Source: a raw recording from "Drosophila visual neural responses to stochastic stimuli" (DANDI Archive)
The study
The authors change ion channel expression in single cell types of the fly's motion-detection circuit and ask how the timing of excitatory and inhibitory inputs sets the speed tuning of the direction-selective cells T4 (light edges) and T5 (dark edges).

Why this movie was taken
It is one of many recordings, here from a living female fly overexpressing the potassium channel slowpoke in Mi1, an excitatory input to T4; other flies carry the Mi1 driver without manipulation. T4 and T5 in the optic lobe express GCaMP6f (brighter when calcium rises); Mi1 is not what is imaged. Left: fluorescence, fixed contrast. Right: dF/F against each pixel's 25th percentile, from -73.1% (black) to +530.5% (white), so no change is dark grey. The clip is 0 to 59.69 s, raw frames 1-780 of 12762, 4 averaged a frame (about 0.31 s at the stated 13 Hz; the series header says 3 Hz, taken as an error). The session included isolated bars, but the stimulus in this clip and its times are not stored. Stripes or uniform flicker are probably stray stimulus light. Stored frames appear already motion-corrected; 144 raw frames shifted by over 8 px were moved back, leaving black margins or jumps. Bleaching is uncorrected. No scale; orientation uncertain.

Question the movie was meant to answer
Does T4/T5 calcium fluorescence change during this minute in a fly with slowpoke overexpressed in Mi1, and if so where, when and for how long?

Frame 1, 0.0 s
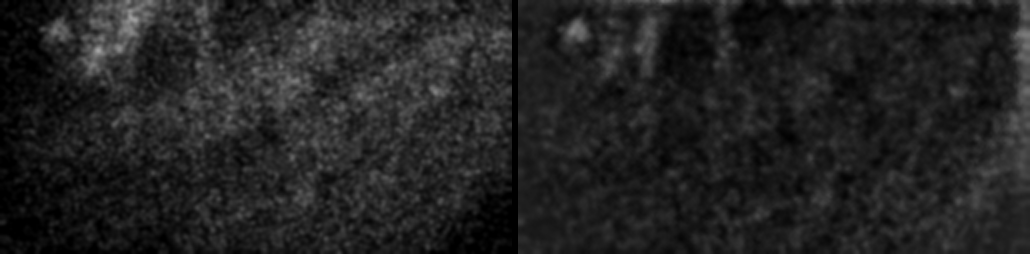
T4 and T5 neurons, the first direction-selective cells of the fly's motion pathway, fill this piece of optic lobe. In the known circuit, T4 dendrites in the medulla combine fast excitation from cholinergic Mi1 and Tm3 with differently timed inputs, including inhibition from Mi4 and C3, so the order in which light edges reach neighbouring columns decides whether T4 is driven. T5 does the same for dark edges in the lobula, without direct Mi1 input, and both send axons to the lobula plate layers. Slowpoke is a calcium-activated potassium channel; extra copies in Mi1 would probably speed its repolarisation and shorten the excitation T4 receives. The wider study asks whether such timing shifts speed tuning; this minute can only show when and where T4/T5 calcium changes.

At the start, most of the T4/T5 neuropil is near its low-calcium baseline, with weak GCaMP6f fluorescence in a broad diagonal band and dF/F mostly dark grey. A brighter patch of processes at one edge, a small spot beside it and a few narrow strips sit modestly above baseline. These may be T4/T5 processes with raised calcium, but strips along a bright tissue border, with raised frame margins, could equally reflect brain displacement. Medulla, lobula and lobula plate cannot be assigned with confidence.

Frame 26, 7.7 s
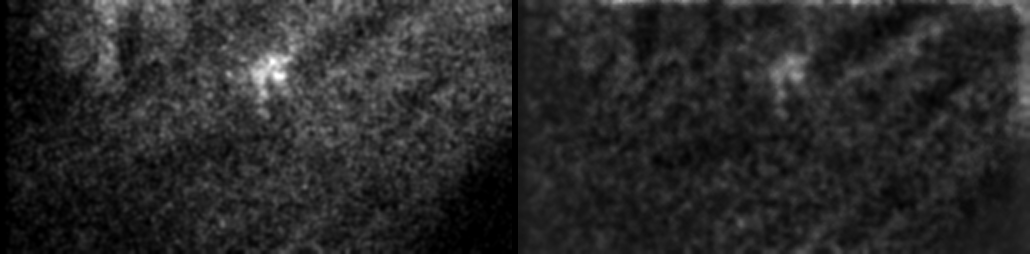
A small group of T4/T5 processes has probably just raised its calcium. A compact cluster within the diagonal neuropil band, with a short beaded branch trailing from it, stands well above baseline in both fluorescence and dF/F. It was near baseline 1.2 s earlier and only starting to rise at 7.4 s. GCaMP6f can report calcium entry that quickly, and a rise confined to so small an area fits drive to one or a few neighbouring retinotopic columns rather than the whole population. Fainter patches appeared near the same place at 0.3-0.6 s and again at 3.4-4.3 s, so these processes may have been weakly and intermittently active before. At 0.3 and 3.4 s one or two other sites, including one in a strip parallel to the band, brightened briefly with them.

The rest of the neuropil stays near baseline. The strips beside the dark gap shift and change shape along with the tissue border, which favours brain movement as their main cause; movement could also have brought the new cluster into focus. Without stimulus times, neither a moving edge nor an effect of slowpoke in Mi1 can be inferred.

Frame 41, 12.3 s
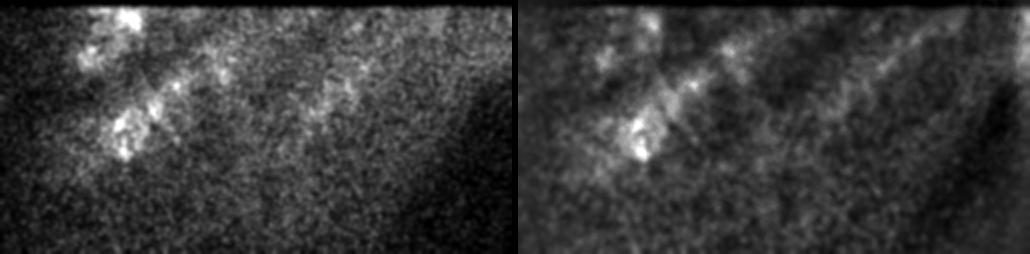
T4/T5 activity has travelled along the diagonal band once, died away, and then returned at the band's other end. The cluster seen at 7.7 s stayed up for about a second. From 8.9 s the signal spread and moved along the band, reaching its far end by 10.2 s, while spots rose in the parallel strip from 9.8 s. This is the order expected if a moving stimulus recruits successive columns, and the brain moved much less than the signal did, although its timing is unknown. By 10.8 s nearly all the neuropil was back near baseline, as expected if calcium is cleared once drive stops, and only small spots in the strip and band stood out at 11.4-11.7 s.

At 12.0 s processes at the opposite end of the band rose first, and by 12.3 s a row of beaded patches extended from a ring-shaped cluster there, with a fainter parallel strip beyond. A row like this fits input to several neighbouring columns within one layer. Brain movement contributes: the bright edge patches and the widened dark corner look alike at 9.2 and 12.3 s, suggesting a similar displacement. Yet different band processes are bright at those two times, which favours a real calcium change in the row.

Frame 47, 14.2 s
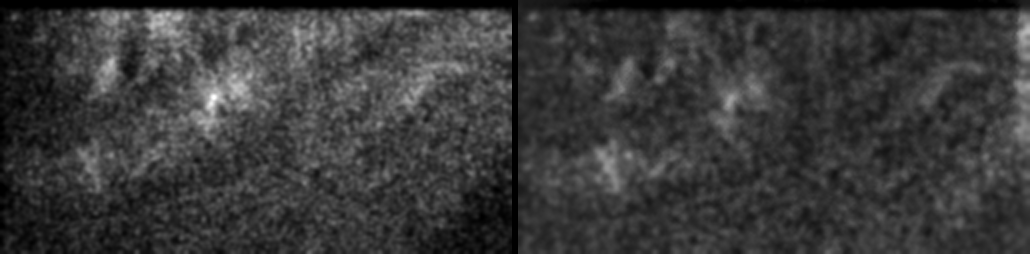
T4/T5 calcium surged and swept along the diagonal band, then largely subsided within about a second. From the end of the band that rose first at 12.0 s, peak activity passed to processes midway along the row at 12.6 s, while the ring-shaped cluster was fading, and to two compact, intensely bright patches by 12.9 s. Neighbouring columns recruited in order would produce this, as would a moving edge, although the stimulus is not recorded. In the parallel strip a second patch moved the same way from 12.3 to 13.2 s, so two sets of processes, perhaps in different layers, probably share the drive. Other flies in this data set, with and without extra slowpoke, also show local bursts at about 12-14 s of their clips, which favours a shared visual stimulus.

The brain shifted during this second too, but its net displacement between 12.0 and 12.9 s was far smaller than the distance the signal travelled. A gap opens near the edge and the dark corner shrinks afterwards, so a change of plane may sharpen the compact patches and hasten their dimming by 13.2 s. Weaker, branched signal lingers to 14.2 s, consistent with calcium clearance and GCaMP6f decay, while a small patch near the band's first end rises modestly from 13.8 s.

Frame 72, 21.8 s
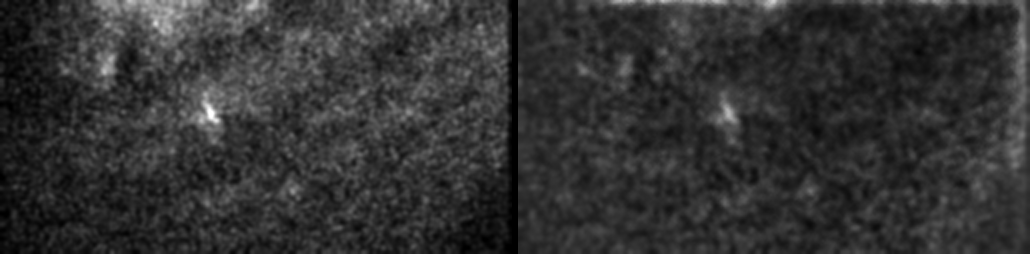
T4/T5 activity has narrowed to one small site, which has stayed raised for more than four seconds after the band went quiet. The lingering signal fell almost to baseline by 15.4 s, and the small patch toward the band's first end also faded, as expected once drive stops and calcium is cleared; weak signal in the parallel strip moved on to its far end until about 15.1 s. From 17.2 s processes at or beside the branched signal of 14.2 s brightened again. They climbed to a plateau by 19.1 s and then fluctuated without returning to baseline, and a compact bright core remains at 21.8 s.

GCaMP6f usually decays within about a second, so this signal suggests repeated or continuing calcium entry into one or a few columns, rather than the tail of the earlier surge. Patches farther along the band were only weakly raised at 19.7-20.6 s, with no ordered sweep. The brain was almost motionless throughout and the patches at the tissue border did not brighten in parallel, which favours calcium over refocusing. The cause is unknown; other flies in this data set are quiet at this time, so a stimulus common to them all is less likely than input particular to this site.

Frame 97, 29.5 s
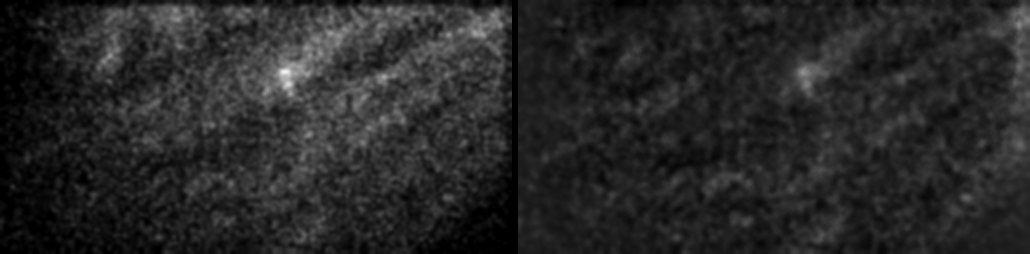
T4/T5 activity left the single site, rose briefly across several parallel strips, then returned to one small group of processes. The compact core was as bright as ever at 22.8 s, dropped by 23.1 s and was diffuse by 24.3 s, as expected once drive ends and calcium is cleared. Between 24.9 and 25.8 s the diagonal band and a separate beaded row rose, both strongest at 25.2-25.5 s. The parallel strip was raised with them and outlasted them, staying bright until about 27.7 s after the row had faded by 26.5 s. From 28.0 s a compact group in the main band brightened, and it flickered at nearly the same place until 29.5 s.

Separate strips may be T4/T5 processes in different layers, each driven at its own time, but no strip shows an ordered sweep here. The broad rise at 25.2-25.8 s includes the tissue border, so a change of plane may contribute; the tissue hardly shifted sideways and the tissue-free corner did not brighten, which makes displacement or stray light unlikely. Most other flies in this data set also show bursts at about 24-26 s, which favours visual drive. The group at 28.0-29.5 s lies away from the 21.8 s site and, being confined, is more likely calcium than displacement.

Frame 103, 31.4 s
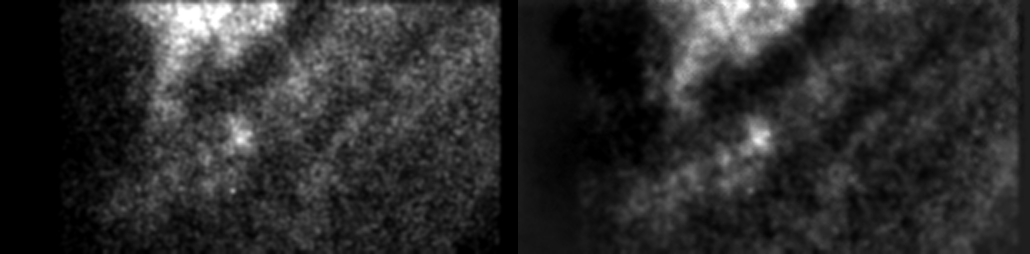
The fly's brain has probably moved substantially, carrying brighter T4/T5-labelled tissue into view, so most of the large new signal need not be activity. An empty margin opened at 29.8 s and widened by 31.4 s. The bright mass beyond the dark gap grew from 30.8 s and advanced with its branch and the gap. Because dF/F compares each pixel with its own baseline, bright tissue moving onto dim pixels mimics a calcium rise. Calcium in that mass could also have risen, but these frames cannot separate the two.

At 29.8 s, as the brain first shifted, the group of processes seen at 29.5 s was still bright as an elongated patch carried along with the tissue, beside a weaker patch in the parallel strip; both faded by 30.5 s, as brief calcium signals or a change of plane would. At 30.8 s a different compact site brightened nearer the gap. It moved with the tissue and was brightest at 31.4 s, so it is a real structure, possibly processes of one or a few columns with raised calcium, though refocusing remains plausible.

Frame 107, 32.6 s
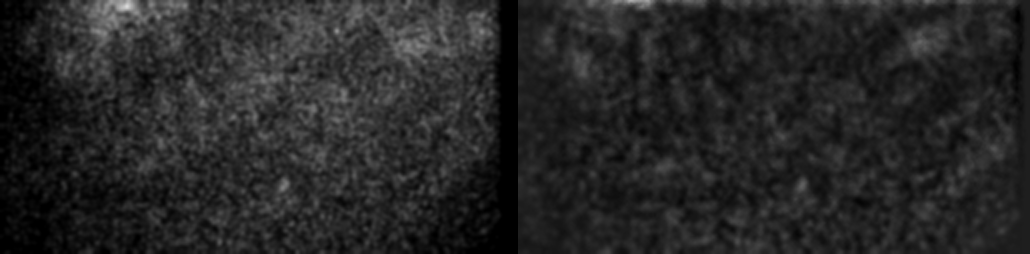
The brain has probably swung back towards its earlier position, and most T4/T5 neuropil again reads near its low-calcium baseline. The bright mass stayed in view until 32.0 s, then withdrew within one frame, by 32.3 s, just as the empty margin vanished. This supports the earlier reading that displaced tissue, rather than a population-wide calcium rise, produced most of that signal.

The compact site beside the gap behaved differently. It held its place and brightness at 31.7 s but was gone by 32.0 s, while the mass and margin were still displaced. Roughly a second of signal from 30.8 s fits a brief calcium rise in one or a few columns, cleared once drive stopped. But the mass lost its branch and the neuropil looked smoother in the same frame, so a change of depth could also have removed it.

A modest patch in processes far along the neuropil, visible at 32.3 and 32.6 s, may be weak new activity or residual misalignment.

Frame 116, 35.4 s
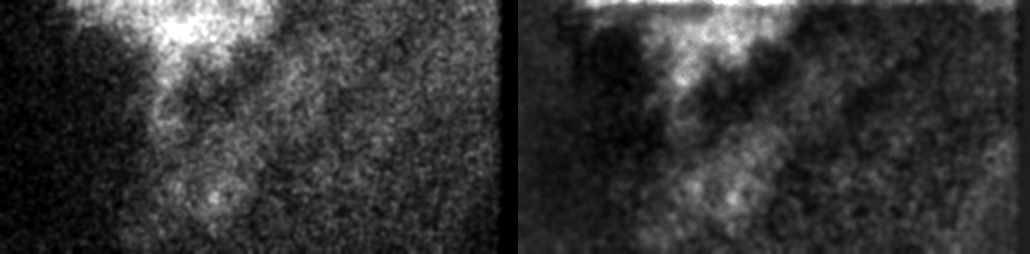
T4/T5 calcium probably rose in several groups of processes for about a second, and then the brain moved again. By 32.9 s a compact site midway along the diagonal band had brightened, together with a small beaded site well away from the band. Followed with the tissue, both stayed at about the same place until 33.8 s, so displacement does not explain them. At 33.5 s the band site was intense and joined by a strip to a bright patch at the far end of the parallel strip; at 33.8 s that patch gave way to beaded ones nearer the strip's other end. Signal passing along the strip would fit columns recruited in turn, but the order rests on few frames. Other flies in this data set also show local bursts at about 33-35 s, which favours visual drive. By 34.5 s the signals had faded, as calcium clearance would predict, but the dark corner had widened, so a change of plane may contribute.

From 35.1 s the bright mass returns with its branch and gap, as at 31.4 s, so displacement probably explains it again. A site in the band near the gap brightens and shifts with it. That recurrence makes refocusing more likely for the similar site at 30.8-31.7 s, without excluding calcium.

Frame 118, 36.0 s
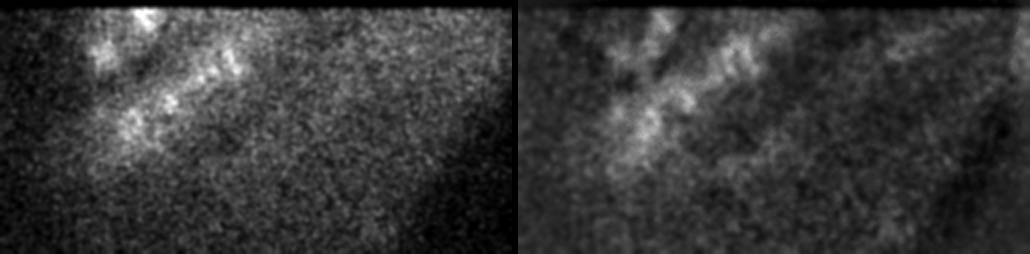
Several neighbouring groups of T4/T5 processes along the diagonal band probably have raised calcium at 36.0 s, but the brain moved in the same 0.3 s, so how much is activity is uncertain. At 35.7 s the band was diffuse. By 36.0 s beaded patches ran along it, strongest toward its two ends, with a faint parallel strip beyond. The bright mass had meanwhile withdrawn to two edge patches and the dark corner had reopened. This arrangement resembles the row at 12.3 s, under a similar displacement. Either the same columns were driven again, or movement brought the same resting processes into focus. The earlier row then brightened further and travelled along the band, which refocusing alone would not explain; a single frame gives no such support to this one.

At 35.7 s the compact site near the gap vanished as the mass lost its branch and the neuropil smoothed, while the mass was still displaced. The same sequence occurred at 32.0 s, so a change of depth now explains that site's loss better than calcium clearance.

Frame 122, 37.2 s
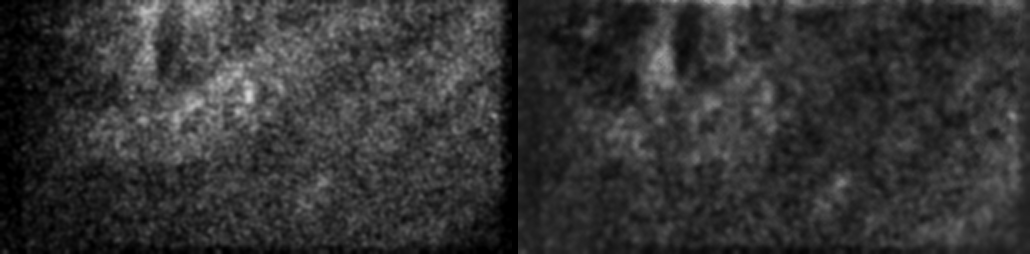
The row of T4/T5 processes lost its bright, beaded signal within 0.3 s, and refocusing probably accounts for much of that loss. By 36.3 s the separate patches had given way to a smoother band, and the two bright patches at the tissue edge dimmed and shifted in the same frame. GCaMP6f can decay nearly this fast, so falling calcium may contribute, but a row lasting about one frame is weaker evidence for synaptic drive to several columns than a longer signal would be. The band stayed modestly raised to 36.6 s, as residual calcium or a different depth of the same neuropil.

From 36.9 s the brain moved again. By 37.2 s the gap had reopened with a raised strip beside it; that pairing of loss and gain is typical of displaced tissue. A small patch of processes well away from the band rose at 37.2 s, possibly weak local activity, though one frame cannot exclude refocusing.

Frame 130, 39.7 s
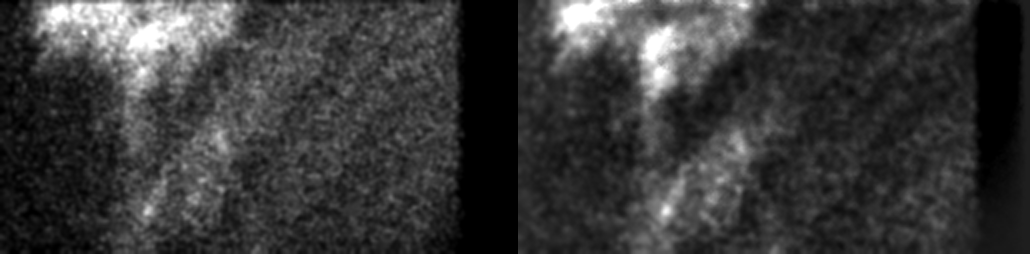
The fly's brain has moved again, in steps, and this probably accounts for most of the T4/T5-labelled signal now in view. From 38.2 s the dark corner reopened, and by 39.4 s the empty margin had widened and the diagonal band had shifted. From 39.4 to 39.7 s the margin hardly changed, yet the bright mass brightened strongly and gained its branch while the band sharpened from a blur into two beaded strips. This reverses what happened at 32.0 and 35.7 s, so a change of depth is the likeliest cause; a calcium rise in the mass remains possible.

At 39.1 s, for one frame, a patch in the far part of the band and another in the parallel strip brightened together. Brief drive to a few columns is possible, but the brain was displaced and one frame cannot exclude refocusing. The patch toward the band's other end stayed modestly raised through most of the interval and travelled with the tissue, as weak continuing calcium or simply a brighter structure would. Its compact bright spot at 39.7 s appeared with the refocusing, so it is weak evidence for new drive. The isolated patch seen at 37.2 s had no clear lasting rise, and no sweep is resolved.

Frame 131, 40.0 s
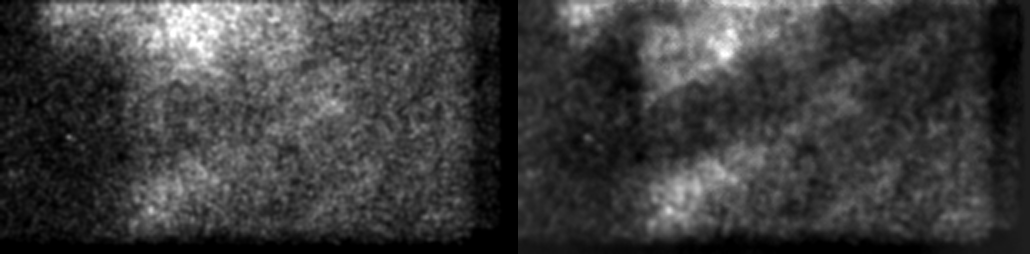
The fly's brain has moved again within 0.3 s, in position and probably in depth, so the loss of T4/T5-labelled signal is not good evidence that calcium was cleared. The bright mass dimmed, shifted and lost its branch as one empty margin narrowed and another opened, while the two beaded strips of the band merged into a smooth patch. Branch and beading have now vanished together a third time, as at 32.0 and 35.7 s, which supports refocusing. The stepped margins also suggest that the brain moved during the averaged frame, and that alone would blur fine processes.

The compact spot in the band is gone too, so it remains weak evidence for drive to one column. Processes toward that end of the band still read broadly above baseline, through residual calcium or because brighter tissue now lies over dimmer pixels. A faint patch farther along the band could be weak activity, but one frame cannot separate it from displacement.

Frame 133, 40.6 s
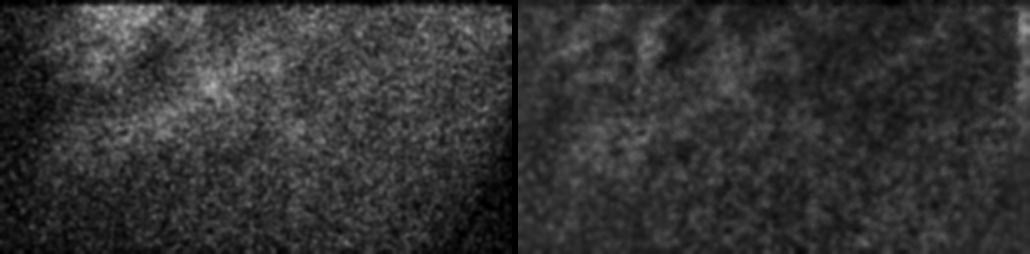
The T4/T5 neurons probably sit near their low-calcium baseline again, as the brain returns towards its usual position. By 40.3 s the bright mass was withdrawing past the tissue edge and one empty margin had closed, and the strong dF/F toward one end of the diagonal band fell in that same frame. By 40.6 s the band is plain again in fluorescence but barely raised in dF/F, as expected of resting GCaMP6f tissue lying over its own baseline. Displacement therefore explains the signal at 40.0 s better than residual calcium, although 0.6 s is also long enough for some GCaMP6f decay.

The patch farther along the band, read at 40.0 s as possible weak activity, roughly follows the tissue through all three frames, and its dF/F fades as the brain returns. It is more likely a group of processes that is bright at rest. No new local rise or sweep stands out, so this interval gives no good evidence of drive to T4/T5.

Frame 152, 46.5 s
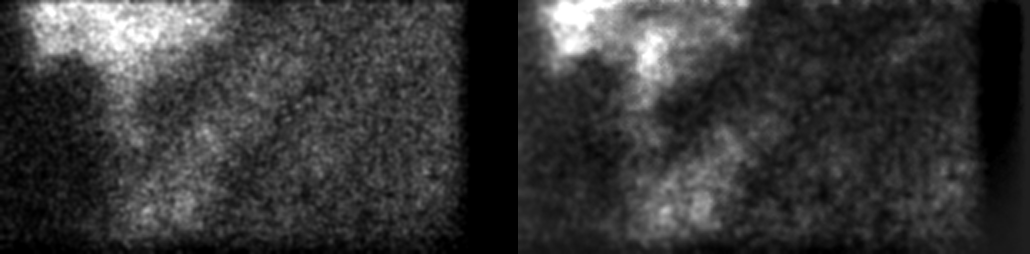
The T4/T5 neuropil has been displaced for most of this interval, and the bright row along the diagonal band between 40.9 and 42.8 s is probably largely a product of that. The row, with a compact core, stood far above baseline in dF/F at 41.2-41.8 and again at 42.5-42.8 s, but its fluorescence rose much less, roughly a fifth above the band's level at 40.6 s. Empty margins on two sides were present throughout those frames, and the row faded in dF/F as one of them closed at 43.1 s. Bright band tissue lying over pixels that are normally dim would produce this pattern. Some calcium entry to a few columns remains possible, since the core became beaded and distinct, but no sweep is visible, and other flies in this data set are quiet at this time. This row is therefore weaker evidence of drive than its brightness suggests.

At 44.9-45.2 s the band rose modestly again as the dark corner widened, leaving small spots at 45.5 s in the band's end and in the parallel strip, through weak activity or refocusing. By 46.5 s the bright mass, branch and gap had returned with a wide margin, the recurring sign of displacement. The band was smooth this time, so branch and beading do not always appear together.

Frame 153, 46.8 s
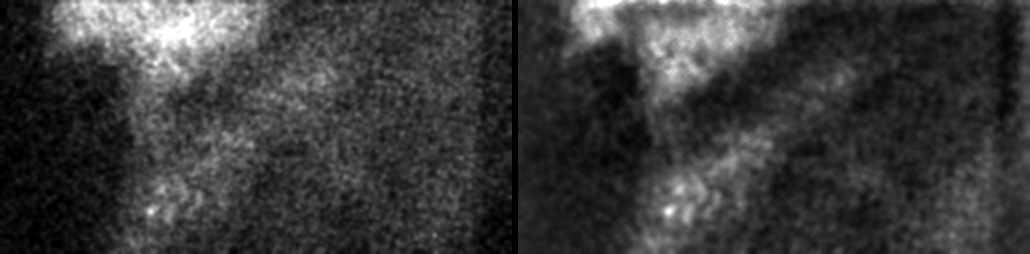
The T4/T5-labelled tissue probably moved again rather than becoming broadly active. Within 0.3 s the bright mass slid along the tissue edge and extended toward the band, absorbing most of its branch, while the dark corner widened and the wide empty margin nearly closed. Within the mass, dF/F fell in one part and rose in another as the tissue shifted, which is typical of displacement against a fixed per-pixel baseline.

Processes at one end of the diagonal band changed in a more local way. The smooth patches of 46.5 s sharpened into a beaded cluster with a compact bright spot, and a thin strip became distinct farther along the band. One or a few columns could have received new drive, and GCaMP6f can rise this fast. However, a similar spot appeared with refocusing at 39.7 s, and faint patches already lay nearby at 46.5 s, so a sharper view of the same processes is at least as likely. No sweep can be read from this single step.

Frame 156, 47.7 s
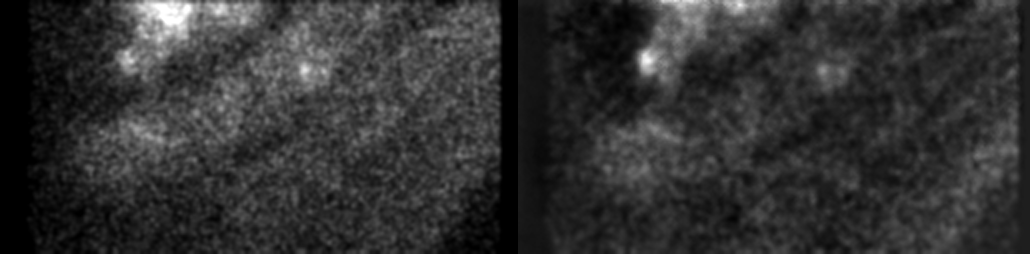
T4/T5 signal moved from one end of the diagonal band to several sites along it, then faded as the brain drifted back; brief calcium rises and refocusing probably both contribute. By 47.1 s a row of compact patches had replaced the beaded cluster of 46.8 s. The shift of the bright mass does not carry the old cluster onto the new patches, so displacement alone explains this poorly; new drive to neighbouring columns or a different depth could. By 47.4 s the row was diffuse, and by 47.7 s only weakly raised, as calcium clearance would predict.

A patch farther along behaved differently, staying visible from 47.1 to 47.7 s and travelling with the tissue. Its compact core at 47.7 s may report continuing calcium in one or a few columns, but its modest dF/F suggests partly resting brightness. The mass meanwhile withdrew, and its tip sharpened into a small spot resembling earlier edge patches, which favours refocusing. Although signal ended farther along the band, that patch was already present at 47.1 s, so no sweep is established.

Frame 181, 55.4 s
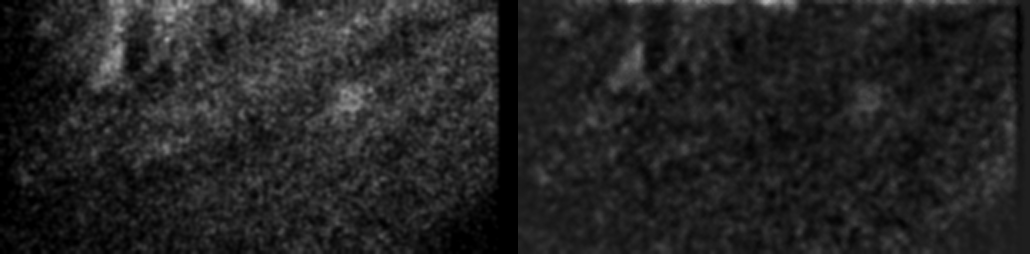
T4/T5 processes in a strip parallel to the diagonal band probably had raised calcium for about two seconds, once the brain settled. The bright mass and the smooth patch at the band's end were gone by 48.9 s, and the spot farther along by 50.2 s, which fits displacement. The strip and band were modestly raised at 49.8 s and weaker at 50.2 s. From 50.8 s the strip brightened, first at its near end; both ends were bright at 51.7-52.0 s, and it faded from 52.6 s to near baseline by about 53.8 s. Its two ends flickered without a consistent order, so this looks like shared drive to several columns in one layer, or spontaneous input to them, rather than a sweep.

The edge process beside the gap moved little. It dimmed while the strip brightened, so the strip's rise is unlikely to be a general brightening or sideways movement, but the dimming may mark slow depth drift that could contribute. The strip's near end stayed weakly raised after the rest had faded and forms the modest compact patch at 55.4 s, through weak continuing calcium in one or a few columns or a structure that is bright at rest. Nothing here isolates an effect of slowpoke in Mi1.

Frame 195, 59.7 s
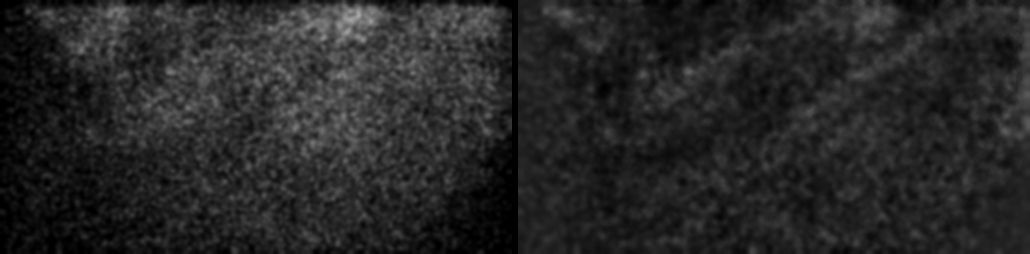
T4/T5 processes in the diagonal band probably had raised calcium for about two seconds, the clearest sustained signal since the brain settled. The small patch of 55.4 s faded by 56.0 s, and the far end of the parallel strip brightened weakly at 56.0-56.6 s. By 56.9 s a compact site in the band had brightened along with part of the parallel strip, and the site stayed bright to 59.1 s. From 57.5 to 59.1 s it held its place while the leading edge of the signal advanced along the band, from an adjacent patch to a long strip and then to a second intense site. Drive recruiting successive neighbouring columns would produce this, as would a moving edge, and the direction is the same as in the surges at 9-10 and 12-13 s. The first site did not fall silent as the front passed, so its columns probably received continuing input as well.

By 59.4 s the first site was gone while the second was still bright, and by 59.7 s that too had dimmed. Loss in this order fits calcium clearance, but the tissue also shifted and blurred at the end, so refocusing probably hastened it. T4/T5 activity in this minute thus appears local and brief, without revealing slowpoke's effect.

